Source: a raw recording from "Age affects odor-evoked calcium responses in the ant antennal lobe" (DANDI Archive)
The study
The authors image the antennal lobe of living clonal raider ants (Ooceraea biroi) aged about two weeks (nurse-like) or two months (forager-like), giving five general odorants, two alarm pheromones or paraffin oil solvent, and ask whether odour coding differs with age.

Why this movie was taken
It is one trial of many in that collection, not chosen for what it shows, so it may be uneventful. A 60-day-old worker (ant6, 10 January 2023) receives 48% propionic acid, a general odorant, triggered from 2.4 to 7.4 s. GCaMP6s in Orco-positive olfactory sensory axons reports calcium in the glomeruli. Right antennal lobe, two-photon; up is lateral, right anterior, though the picture may be rotated or mirrored. Top row: mean of 4 planes 25-70 µm deep; bottom: 4 planes 85-130 µm. Left: fluorescence, contrast set separately per row. Right: dF/F against the first 3 volumes (dark grey none, brighter a rise, black a fall). 40 volumes, 1.21 s apart, 0-47.18 s; pixels 0.385 µm. Only 8 of 33 planes are used, so some glomeruli are missed. Planes are aligned in x and y only; depth shifts can cause flicker or mottling, and bleaching slow dimming.

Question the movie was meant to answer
Does calcium in the glomeruli change around this odour pulse in an older ant, and if so where and when?

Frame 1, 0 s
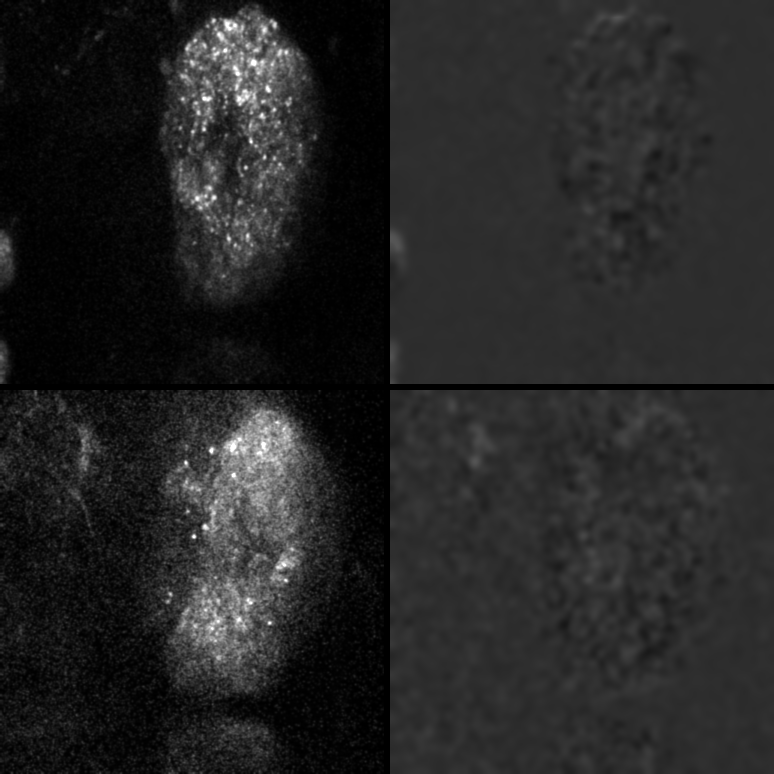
The antennal lobe is the ant's first olfactory relay. Each olfactory sensory neuron in the antenna generally expresses one odorant receptor together with the co-receptor Orco, and neurons sharing a receptor converge on the same glomerulus. Clonal raider ants have about 500 glomeruli. When an odorant opens the receptor-Orco channel, the neuron fires, calcium enters its axon terminals, and transmitter passes the signal to projection and local neurons. GCaMP6s sits only in the Orco-positive axons, so it reports this sensory input rather than the lobe's output. The coming pulse tests which glomeruli propionic acid recruits in a forager-aged ant. In flies, acids are detected largely by Orco-independent ionotropic receptors, so the response here could be sparse.

The axons are now at rest, before the odour. Resting GCaMP6s fills an oval neuropil in both depth ranges, around a darker interior that probably holds few sensory terminals. The bright specks may be dense terminals or, in an ant this old, autofluorescent granules. dF/F shows only weak mottling with no glomerulus-shaped rise. This volume contributes to its own baseline, so the flatness argues against a large early fluctuation but does not show that the neurons are silent.

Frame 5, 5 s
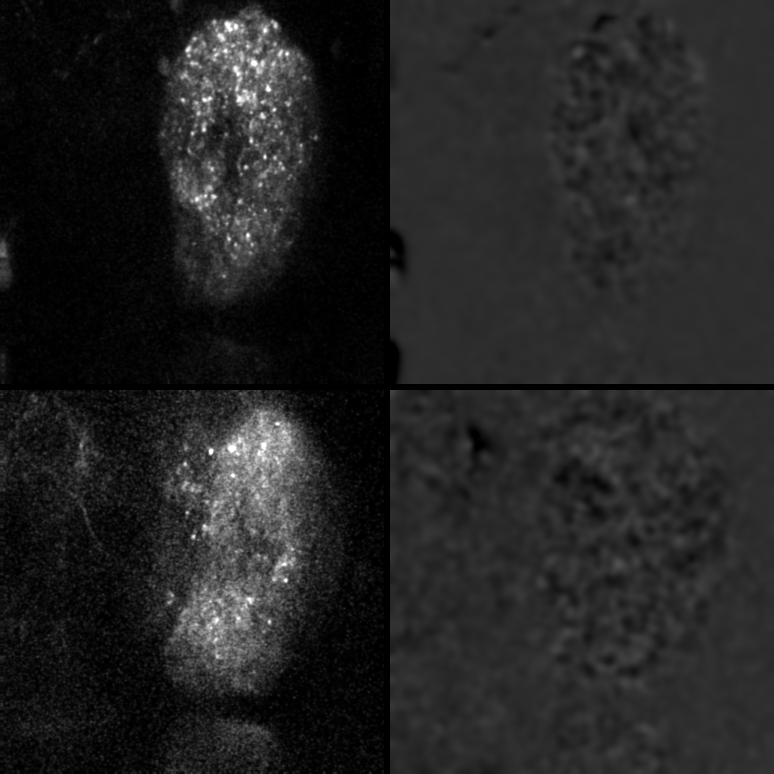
The sensory axons show no clear calcium rise about 2.6 s after the odour trigger. This silence cannot yet be read as a failure to detect propionic acid. In other recordings from this study, the first compact rises in the same kind of axons appear only between about 5 and 8 s, so the odour probably needs a few seconds to reach the antenna and drive the neurons. dF/F in both depth ranges has become only a coarser mottle of small rises and falls, with no glomerulus-sized patch that brightens and persists.

The clearest falls lie outside the lobe, in a fibre-like structure beside the deep neuropil and in bodies at the field edge. They were already beginning by 2 s, before the odour is likely to have arrived, so the tissue is probably drifting in depth. A small dark patch in the deep lobe, new at 5 s, probably has the same cause. A bright bundle of terminals at the deep lobe's anterior edge has also begun to dim, by just under a tenth. GABAergic inhibition of the terminals could lower their calcium, but one volume cannot show that.

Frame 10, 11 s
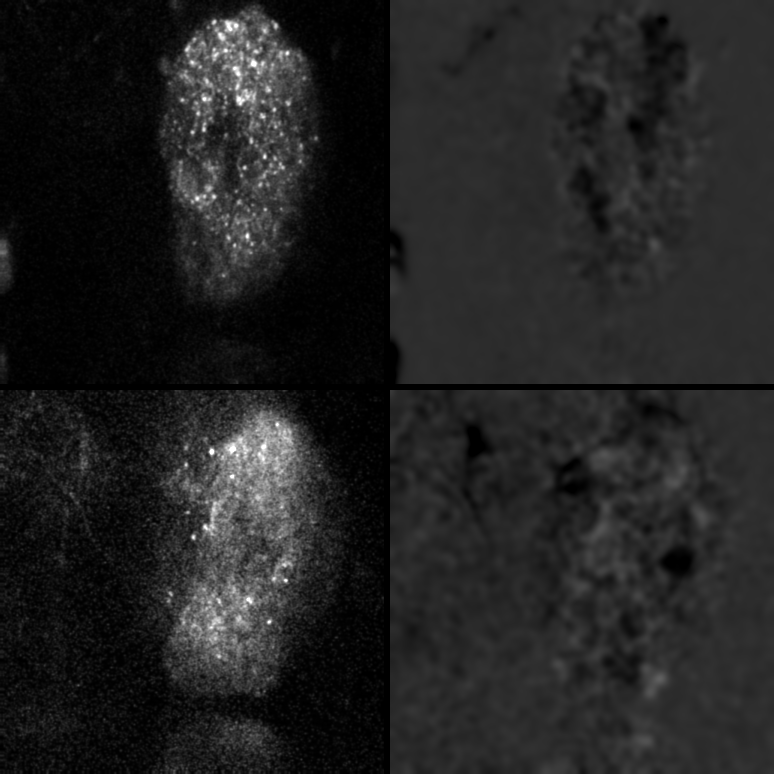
The Orco axons may now be starting a weak, delayed response, about when the pulse ended at 7.4 s. In the deep planes, the lobe's medial tip and the labelled tissue across the dark gap beyond it brighten from 8 s to about 10-15%, and a lateral-anterior patch reaches about 12% by 11 s. In this ant's 3-hexanone trial the two medial sites rise strongly together, and in another of its propionic acid trials the tissue across the gap rises in these same seconds. Their pairing is therefore not a sign of movement by itself, although the medial tip lies on the lobe's edge, where a small shift would also brighten it.

The falls are plainer. The compact spot at the deep lobe's anterior edge has dimmed steadily since 5 s, losing about a quarter of its fluorescence. The same site responds to 3-hexanone in this ant, so it is probably one glomerulus. Nearby specks and neuropil barely change, so odour-suppressed receptor neurons or GABAergic inhibition are possible, as is a small displacement. Several shallow patches dim from 7 s, as they do after about 8 s in other propionic acid trials; this could be inhibition or a movement that the odour provokes. The bodies outside the lobe partly recover and darken again, so some back-and-forth movement is certainly present.

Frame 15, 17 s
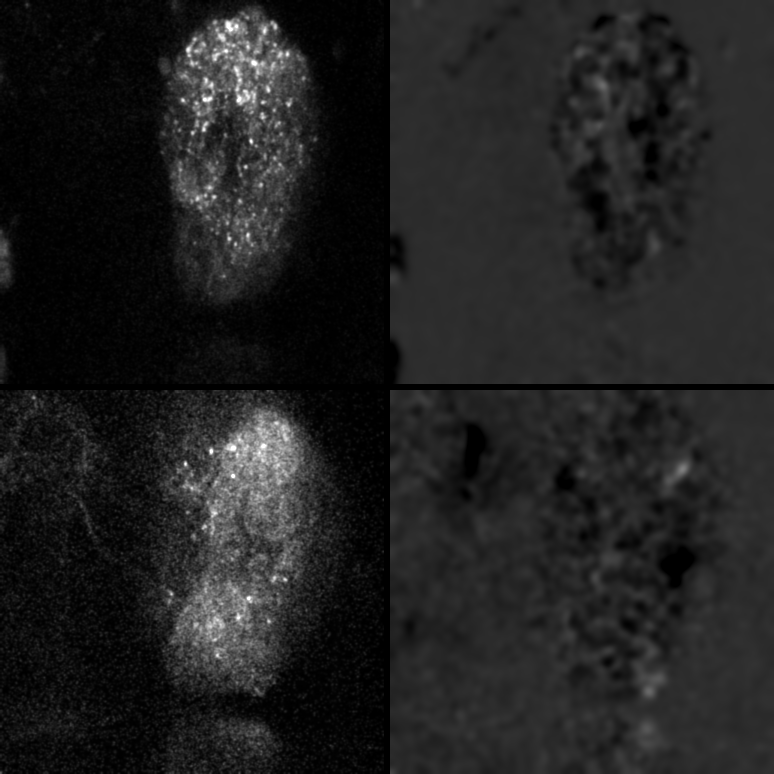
The Orco axons of one glomerulus are probably responding to propionic acid, slowly and weakly. The lateral-anterior rise in the deep planes reaches about 20% by 13 s and holds there through 17 s, over a patch roughly 9 µm across, and the diffuse neuropil brightens more than the specks. In another propionic acid trial on this ant, a strong rise at nearly the same lateral-anterior place, in the shallow planes, begins at 7-8 s and passes 70% by 15 s. Two other old ants show compact lateral-anterior rises on a similar schedule. The late, lasting time course therefore fits odour drive. In flies, a 5 s odour can hold calcium up in receptor-axon terminals for 40-90 s, partly from intracellular stores (PMC3226658). The glomerulus may lie largely outside the planes sampled here. Moving tissue may still contribute, because the rise narrows to a streak at 17 s.

The compact anterior fall deepens to nearly 40%, while two specks beside it stay visible. Displacement alone explains that poorly, so lasting suppression of one glomerulus becomes more plausible. Elsewhere, shallow dimming grows patchy, small rises appear beside rearranged specks, and the fibre outside the lobe stays dark, which still fits a modest displacement.

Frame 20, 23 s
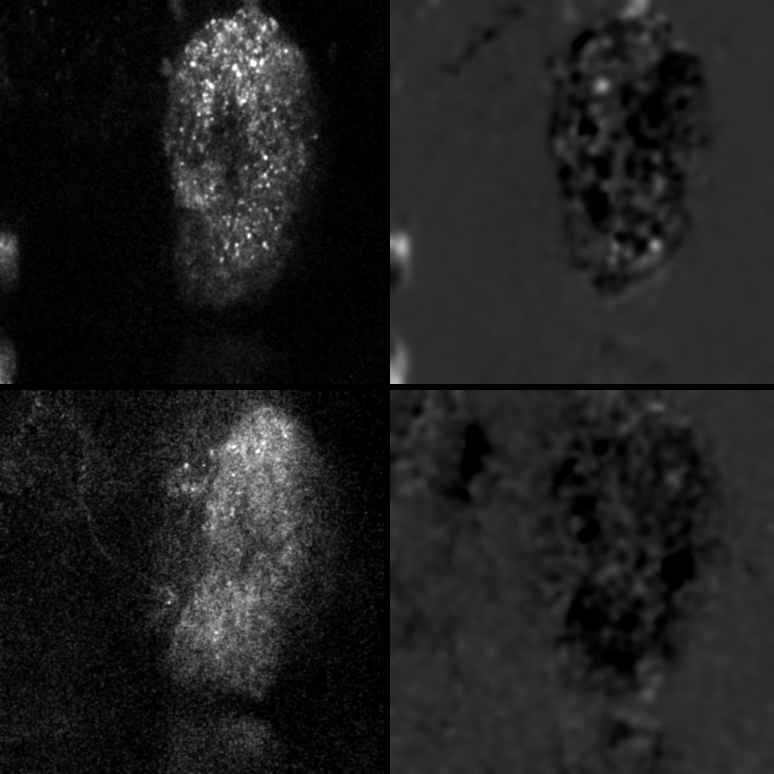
The antennal lobe probably shifts abruptly in depth at 23 s, rather than its Orco axons falling silent together. From 18 to 22 s the terminals changed little and some of the shallow dimming eased. Then, within one volume, the deep lobe lost nearly a tenth of its fluorescence, dark patches spread through both depth ranges, fine specks in the deep neuropil blurred, and bodies at the field edge went from near baseline to bright. GABAergic inhibition or falling receptor drive would not explain brightening outside the lobe alongside dimming within it. A muscle contraction or gut movement pushing the brain in depth would, though the cause is not visible.

The lateral-anterior rise, the best candidate for odour-driven input, lasted to 22 s and vanished with the shift. Its glomerulus has probably left the imaged depth, so its calcium need not have fallen. The specks beside the compact anterior fall, visible until 22 s, fade at the same moment. From here on, lost calcium and a displaced structure cannot be told apart at that site. In the shallow lobe, a compact posterior-lateral rise has strengthened since 17 s and survives the shift; it sits on bright specks, so rearranged terminals or granules are its likelier source.

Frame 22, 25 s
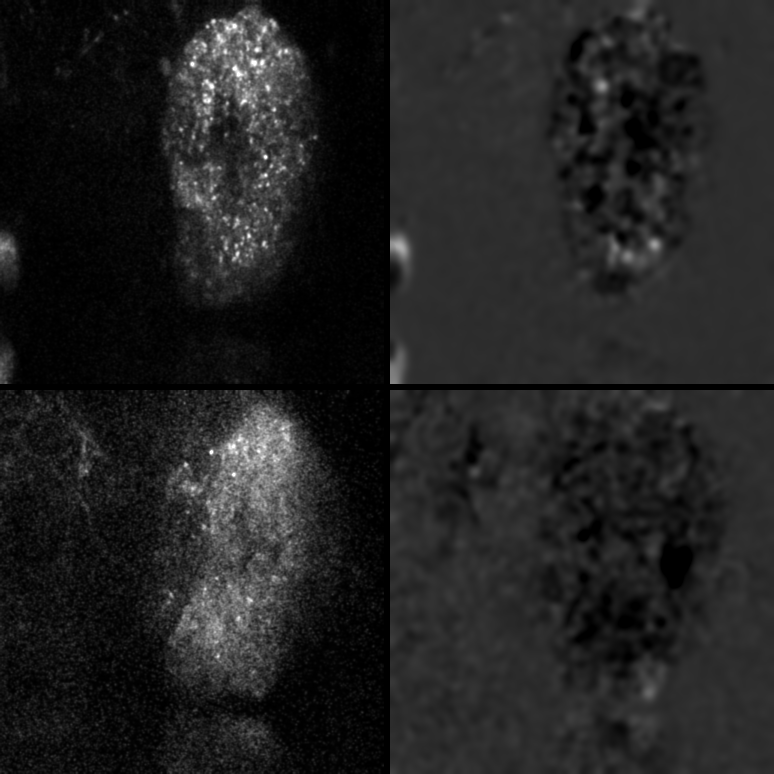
The lobe appears to be settling part of the way back after the jump at 23 s, with no broad calcium rise in the Orco axons about 17 s after the pulse. The fibre-like structure posterior to the deep lobe sharpens at 24 and 25 s and its dark patch shrinks, while the dark patches in the deep neuropil and some in the shallow neuropil ease with it. Fibres and terminals recovering together suggest tissue returning toward its starting depth, rather than inhibition wearing off. The return is incomplete, because the bodies at the field edge remain bright on one side and dark on the other, and the lateral-anterior rise does not come back.

The compact anterior fall stays dark as its surroundings recover, but one of the specks beside it also remains clearly dimmed, so its original depth has not been restored. One glomerulus may have lost calcium, either suppressed by the odour or relaxing from elevated activity during baseline, and a displaced bright bundle would look the same. Near the shallow lobe's medial end, a small patch of rises has merged slightly, but it coincides with bright specks and is probably their displacement.

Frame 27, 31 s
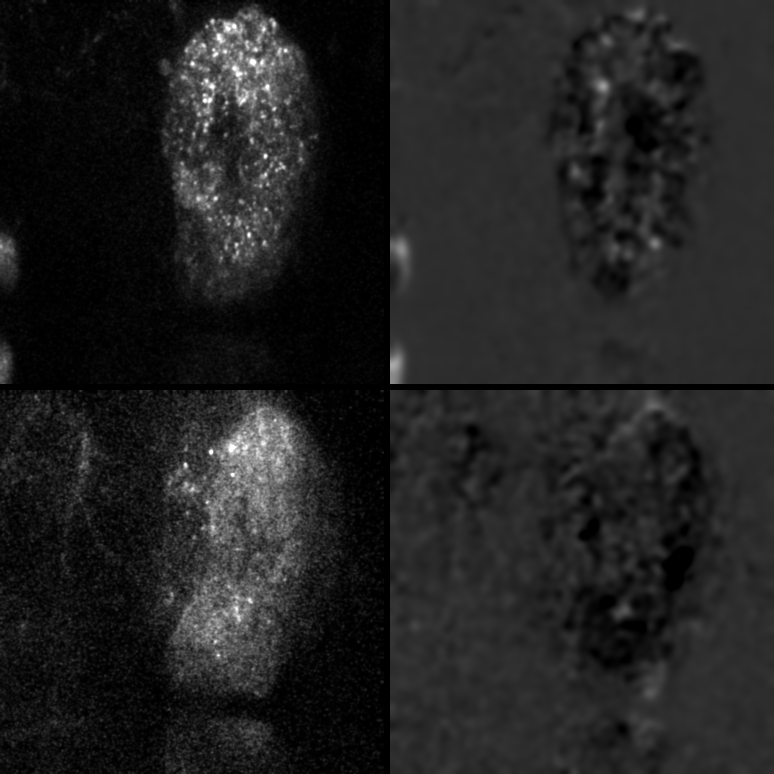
The lobe keeps settling until about 28 s and then holds roughly steady, and the Orco axons show no broad calcium rise more than 20 s after the pulse. The posterior fibre is nearly back to its starting brightness at 27 s, then dims again while a different stretch comes into view by 31 s. The deep medial dimming, which had eased, deepens a little at 31 s. The tissue is therefore still creeping in depth, without another abrupt jump like the one at 23 s.

A small rise inside the dimmed medial region builds from 27 s, passes its starting brightness at 29 s and persists at 10-15%. One glomerulus firing spontaneously could do this, and the neuropil between specks brightens too. Yet a cluster of bright specks emerges at the same place and time and brightens most, so new terminals or granules have more likely entered the imaged depth. In the shallow lobe, a small posterior rise beside a fall, present since 28 s, probably has the same origin.

The compact anterior fall persists with small changes of outline. Movement thus affects its shape, while a lasting calcium decrease in one glomerulus remains possible.

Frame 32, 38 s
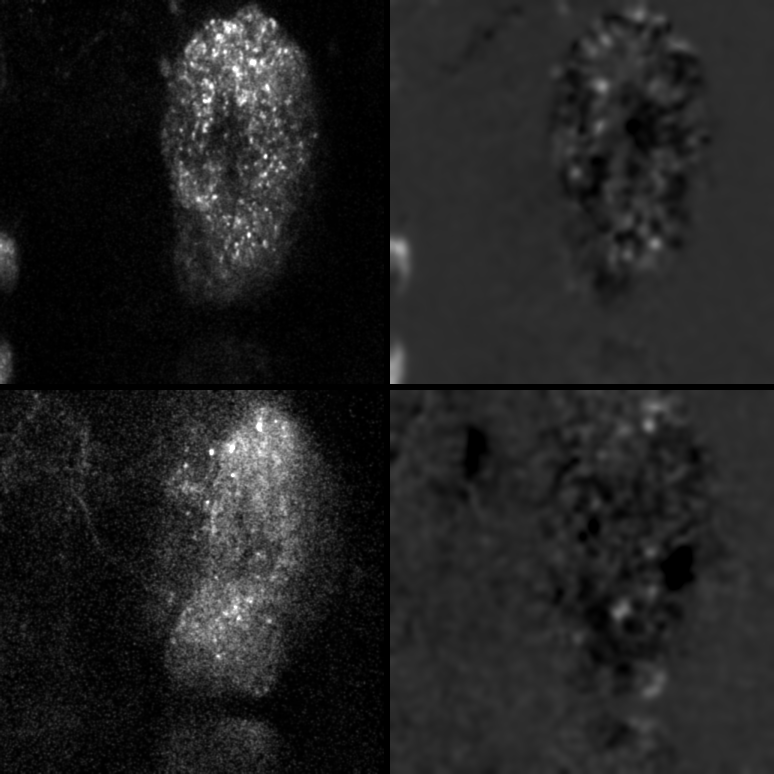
The Orco axons still show no broad calcium rise about 30 s after the pulse, and the lobe creeps slowly back with small reversals. Deep fluorescence has regained about half of what it lost in the shift at 23 s, and shallow fluorescence more, which argues against bleaching as the main cause of the dimming. The deep medial dimming eases at 33-34 s, returns at 35 s and eases again by 36 s. The compact anterior fall narrows between 31 and 36 s without following each of these reversals, and its core stays dark throughout. A lasting calcium decrease in one glomerulus therefore remains possible, as does a bright structure lost from these depths.

Outside the lobe, the main stretch of the posterior fibre fades from 34 s and its dark patch grows, while a thin oblique branch becomes clearer. This fits different parts of the fibre passing through the imaged depth.

A rise at the deep lobe's lateral tip strengthens from 35 s to about 20% and resolves into small spots as a bright speck appears there. Like the medial rise, which has grown to a similar strength, this is probably terminals or granules moving into view, although late spontaneous firing cannot be excluded.

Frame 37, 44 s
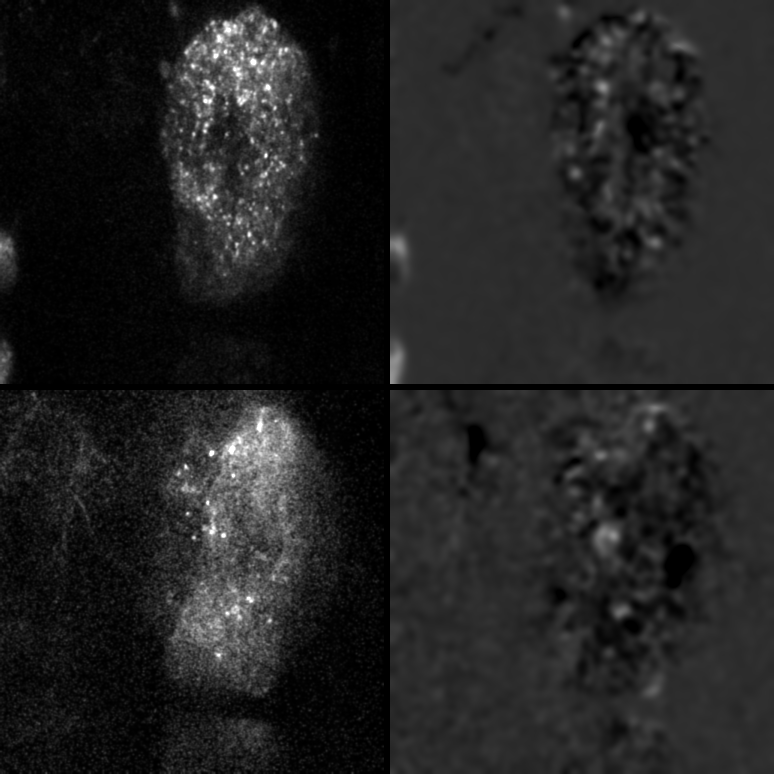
A compact patch near the posterior border of the deep neuropil brightens suddenly between 40 and 41 s, from either late calcium entry in one glomerulus or a small local movement of its Orco axons. The patch is about 9 µm across, is absent at 40 s, exceeds 20% at 41 s and passes 30% by 44 s. The rest of the lobe keeps its fine structure across this step, so a whole-lobe jump like that at 23 s is not the cause. Bright specks emerge at the same place and time and account for its strongest part, and short streaks of rise and fall appear lateral to it, which favours local movement. The neuropil between the specks also brightens gradually, so spontaneous firing remains possible. Starting more than 33 s after the pulse ended, it is very unlikely to be direct drive by propionic acid; odour-driven rises in other trials begin within a few seconds of the pulse.

The fibre outside the lobe shows that some movement continues: its oblique branch fades by 40 s, and a forked stretch is visible by 44 s. The compact anterior fall changes outline at 41 s, yet its core stays dark, so a lasting calcium decrease and a displaced bright structure still cannot be separated.

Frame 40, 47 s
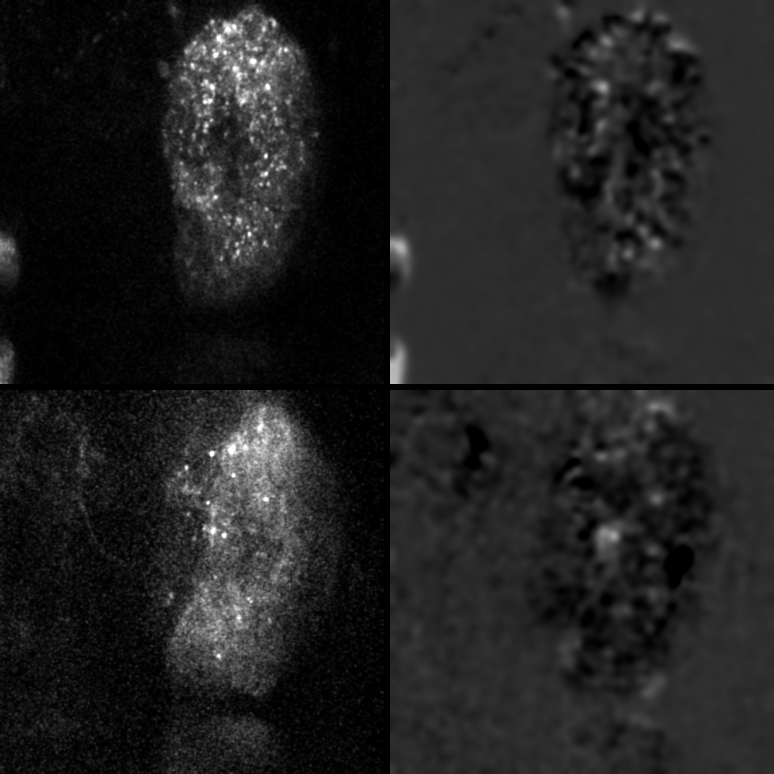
The recording ends with no strong, odour-locked calcium rise in the Orco axons of these planes, and with the weak lateral-anterior rise of 8-22 s as the best candidate for odour-driven input. The tissue keeps shifting. The medial rise present since 29 s fades from 44 to 47 s as its cluster of bright specks dims, which strengthens the view that terminals or granules moved through the imaged depth. A small posterior rise in the shallow lobe weakens, and the forked fibre gives way to a thin, curved stretch.

The roughly glomerulus-sized posterior rise persists with its specks, so late spontaneous firing remains possible. The compact anterior fall never recovers. Terminals can stay changed for tens of seconds after a 5 s odour, so its length alone does not exclude suppression of one glomerulus, but a bright structure displaced for good at 23 s would leave the same mark.

Propionic acid does excite Orco axons in this ant: another trial shows a strong, lasting rise in one lateral-anterior glomerulus. Its near-absence here is probably a matter of which depths were sampled, although weaker odour delivery or adaptation cannot be excluded. Unlabelled ionotropic-receptor neurons may respond as well.

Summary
Orco-positive sensory axons carry odour input from the antenna to the antennal lobe. Odorants opening receptor-Orco channels make the neurons fire, and calcium entering their terminals brightens GCaMP6s. Axons sharing a receptor converge on one glomerulus, so direct drive should produce compact rises soon after odour arrival, which other trials place about 3-6 s after the trigger.

No strong rise was seen in these planes. A weak lateral-anterior rise in the deep lobe began at about 8 s, held near 20% from 13 to 18 s and vanished at 23 s, when the lobe probably shifted abruptly in depth. A compact fall at the deep lobe's anterior edge began at about 5 s, reached nearly 40% by 17 s and lasted to 47 s. Patches of shallow neuropil dimmed from 7 s. The lobe partly resettled by 28 s and crept afterwards, without another whole-lobe jump. Later local rises, medial from 29 s and posterior from 41 s, appeared with bright specks. Fibres and bodies outside the lobe changed too, so moving tissue probably explains most changes after 23 s.

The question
The movie answers partly. Calcium probably rises weakly around this pulse in one lateral-anterior glomerulus, from about 8 s until the shift at 23 s removes it. Another propionic acid trial on this ant shows a strong rise, above 70%, at nearly the same place in the shallow planes, and two other old ants show compact lateral-anterior rises from about 8-11 s. Orco axons therefore do detect the acid, and the weak signal here probably reflects the depths sampled; weaker delivery or adaptation remain possible. The medial tip and the tissue beyond it also rise from 8 s, at sites that respond to 3-hexanone in this ant, but movement may contribute. The compact anterior fall, plain at 11, 25, 38 and 47 s, may be an odour-related decrease. The posterior rise at 41-47 s is too late for direct odour drive. One trial without a solvent or young-ant comparison says nothing about ageing.

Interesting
1. The anterior fall overlies a bright bundle that responds to 3-hexanone in this ant, so it is probably one glomerulus. The bundle dimmed from about 5 to 17 s while specks beside it stayed visible, which suggests suppression or relaxation from baseline activity; after 23 s the specks fade too, so displacement may hold it dark. Confidence in a calcium decrease is low to moderate. Tracking it in all 33 planes across repeated acid and solvent pulses, with a calcium-insensitive marker, would test this.

2. The lateral-anterior glomerulus may hold its calcium long after the 5 s pulse, as it does in this ant's other propionic acid trial, where the rise lasts to 47 s. In flies, receptor-axon terminals given a 5 s odour stay active for 40-90 s, partly through intracellular calcium stores (PMC3226658). Confidence that the weak rise here is the same glomerulus is moderate. Matching it in the full stack, then blocking store release, would test both ideas.

3. The posterior patch rising at 41-47 s could be spontaneous firing in one glomerulus, but bright specks emerging there make local movement likelier. Bright specks also pack the shallow neuropil and may be dense terminals or age-related autofluorescent granules. Confidence in activity is low. Long odour-free recordings with depth correction, and spectral imaging of GCaMP-negative young and old ants, would separate these.

